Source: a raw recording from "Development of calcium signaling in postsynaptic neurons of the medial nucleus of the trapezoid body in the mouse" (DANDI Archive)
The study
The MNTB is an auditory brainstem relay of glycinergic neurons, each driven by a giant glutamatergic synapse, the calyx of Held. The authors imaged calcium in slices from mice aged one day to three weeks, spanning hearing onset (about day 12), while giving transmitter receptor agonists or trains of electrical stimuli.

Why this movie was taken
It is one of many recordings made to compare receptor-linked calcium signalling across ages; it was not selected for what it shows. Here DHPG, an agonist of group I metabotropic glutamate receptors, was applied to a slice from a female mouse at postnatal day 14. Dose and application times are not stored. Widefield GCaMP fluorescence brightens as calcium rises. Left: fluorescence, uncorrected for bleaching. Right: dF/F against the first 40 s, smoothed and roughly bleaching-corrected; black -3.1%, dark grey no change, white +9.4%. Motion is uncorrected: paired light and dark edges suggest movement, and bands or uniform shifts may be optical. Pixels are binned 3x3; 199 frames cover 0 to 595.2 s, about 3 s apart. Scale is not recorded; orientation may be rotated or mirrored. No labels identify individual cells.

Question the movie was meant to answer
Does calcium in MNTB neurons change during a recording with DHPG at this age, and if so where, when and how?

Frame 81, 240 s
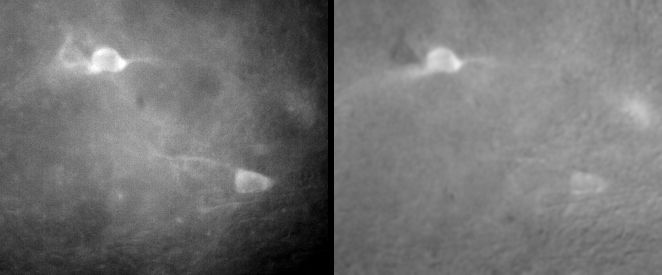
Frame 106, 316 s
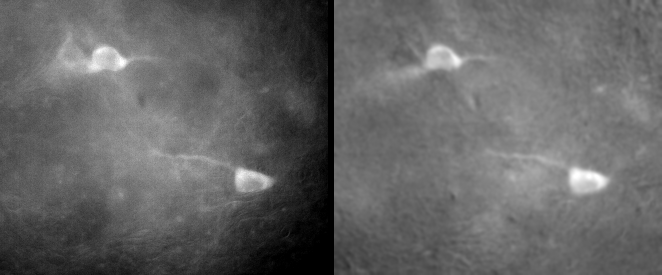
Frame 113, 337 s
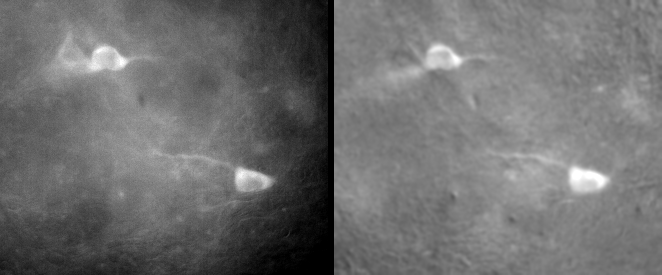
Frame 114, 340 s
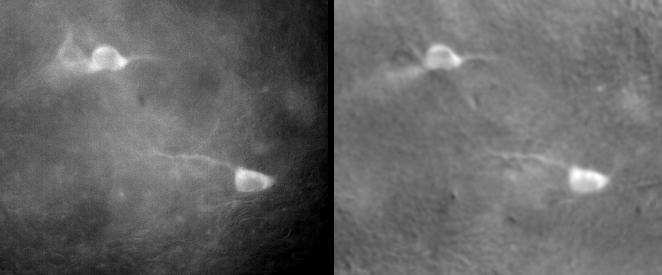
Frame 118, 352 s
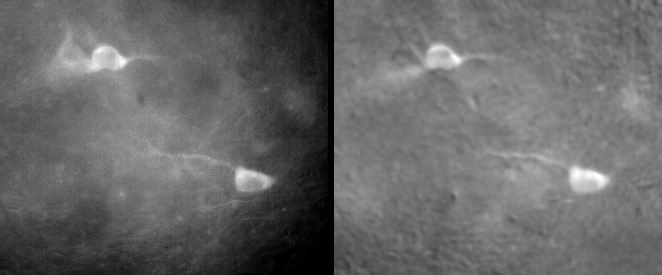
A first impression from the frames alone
Two neurons in one slice respond with different calcium waveforms: separate transients that fuse into a plateau versus a smooth ramp. Seen: the solitary soma gives transients at about 216, 231, 262 and 283 s on a rising baseline. It then holds a plateau that peaks at about 325-331 s. The rounder neuron ramps from about 153 s without separate peaks. Established: group I mGluRs can drive IP3 store release, cation conductances and firing. Inference: spacing of about 15-30 s could be store oscillations giving way to maintained entry, or bursts turning into tonic firing. The smooth cell may have stronger receptor coupling or faster firing that 3 s sampling blurs.

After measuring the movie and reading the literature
One neuron's calcium steps up while another's ramps
In one brain slice given the same drug, one neuron's calcium rose in about six abrupt jumps that built into a sustained rise, while another neuron in the same view rose earlier without such jumps; the cause of the jumps was not tested.

The tests that would decide the cause (TTX, channel block, store depletion, patch recording, faster imaging) cannot be run on this file. What follows separates what is seen from what is guessed.

Seen: two well-focused glycinergic neurons in one P14 slice responded differently during a DHPG recording. The rounder one rose from about 150 s and was near its level by about 190 s. The solitary tapering one stayed near baseline until 213 s, then rose in jumps at 216, 231, 246, 261, 276 and 282 s. Those at 231 and 261 s are large (2.2% and 1.7%, 42 and 32 times noise after flicker removal). The others are 0.5-0.95%, and two of them weaken to 7-8 times noise at a second point on the soma. Two more small rises, at 252 and 258 s, make the exact count uncertain. The level between jumps climbed until a broad peak at 324-330 s.

The jumps are not drift or flicker: shift is 0.1 pixel or less at the large ones, and flicker regression and either gamma choice leave them. The first reader's refutation test was run and did not refute. The rounder cell shows no positive jump at any of the six frames. A train injected into its trace at full or half size was found, but a quarter-size train was not clearly found, so smaller or faster events there remain possible. One rise at 243 s coincides with a background step.

Not decided: mechanism. I lean to spike bursts at 45%, because the process brightens in the same frame at 231 s and because the source paper reports DHPG-evoked spikes in 2 of 10 MNTB cells of 2-3-week mice with voltage-gated channels unblocked. But only that one event is clear in the process, and the decays are slow. Store oscillations stand at 35%; they are published, with mixed waveforms, in striatum. The 15 s rhythm is weak: p 0.083 without the two large jumps, and possibly aliased.

It did not recur as a full-size train in any of five other movies. That absence is limited: full-size injections were recovered at 17/19, 15/40, 35/40, 19/40 and 37/40 points, and half-size ones mostly were not. One P21 point met the rule, but as a single rise and fall.

The nearest opened paper is the source itself, which averages 8-12 cells and analyses amplitude and area; its Fig 3A grey traces could not be viewed. What remains is one cell's calcium record of a probably known effect. The waveform difference is real in this pair; it should not be read as two classes of MNTB neuron.

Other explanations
1. Store-release oscillations with maintained entry, about 35%. For: DHPG couples to stores; multi-second decay; weak process signal in 5 of 6 events (though a thin process is also harder to measure). Against: rise within 3 s including the process at 231 s. Untested.
2. Bursts of transmitter release from inputs driving the cell, about 12%. For: raised by the authors. Untested.
3. Optical, motion or blob artefact for the large steps, under 3%. Flicker regression leaves them; shift at them is 0.1 px or less. Flicker did inflate small steps: apparent drops of 0.4% at 339 and 354 s shrink to 0.2% or less after regression, so the 0.4-0.6% rises are the least secure.
4. The rounder cell fires faster than 3 s sampling resolves, or has jumps below about a quarter to half the size: not excluded. A difference in waveform is not proof of a different mechanism.
5. Aliasing of faster events makes the 15 s spacing: not excluded.

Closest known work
Nearest opened: PMC13679670, same drug, nucleus and age; averages only, and notes DHPG-evoked spikes in 2/10 cells. Left as new: a single-cell calcium example of stepwise rises, n = 1.
PMC3893197 (opened): mGluR-dependent slow calcium oscillations in striatal neurons and glia at 2 s sampling, TTX-resistant, store/IP3-dependent; one cell showed bursts of transients plus long-lasting ones, another short frequent ones. Same: mixed waveforms in neighbouring cells. Differs: spontaneous, other region.
PMC3197673 (opened): DHPG releases stored calcium through mGluR5 in dissociated hippocampal neurons.
PMC10330867 (not open; title and citation only): mGluR-triggered temporally patterned spike-dependent transmission in mouse MNTB neurons; may be closer still.
PMC7480245 (not open): group I mGluRs enhance spontaneous glutamate release at this synapse, per the source's citation.

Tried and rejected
AGAINST MY READING: the process follows clearly in 1 of 6 events; two small rises drop to 7-8 SDs at a second soma point; 252 and 258 s also rise; the rounder cell has one >8 SD rise at 243 s; periodicity weakens to p 0.083 without the large rises; injected half-size trains are mostly missed in the other movies. The P21 movie flagged 2 points: abrupt single rises and falls, at points I could not assign to clear cells. In rec_16244104 one cell showed a rise at 177-180 s and a fall near 250 s, and a check mapped a 0.84% step at frame 117; neither is a train.
DATA HANDLING: the excerpt drops 1 of 200 raw frames and keeps every other; the movie is 3x3 binned, 8-bit and gamma-mapped. The gamma direction was not settled by the right panel, but the steps survive both choices (2.6 or 2.3% at 231 s, 2.2 or 1.6% at 261 s). No time averaging is stated; out-of-focus light is present (widefield), but the blob beside the soma has no steps. Saturation: at most 1 pixel in the solitary soma in sampled frames; up to about 105 in the rounder cell's crop, which could hide peaks on its bright rim after about 240 s.
CORRECTED: a check's noise estimate was inflated by joining two quiet stretches. In a check my event list was one frame late (fixed) and the injected train sat one frame late, which does not change detectability. Searches found no matching auditory report; PMC6146494 was not open.

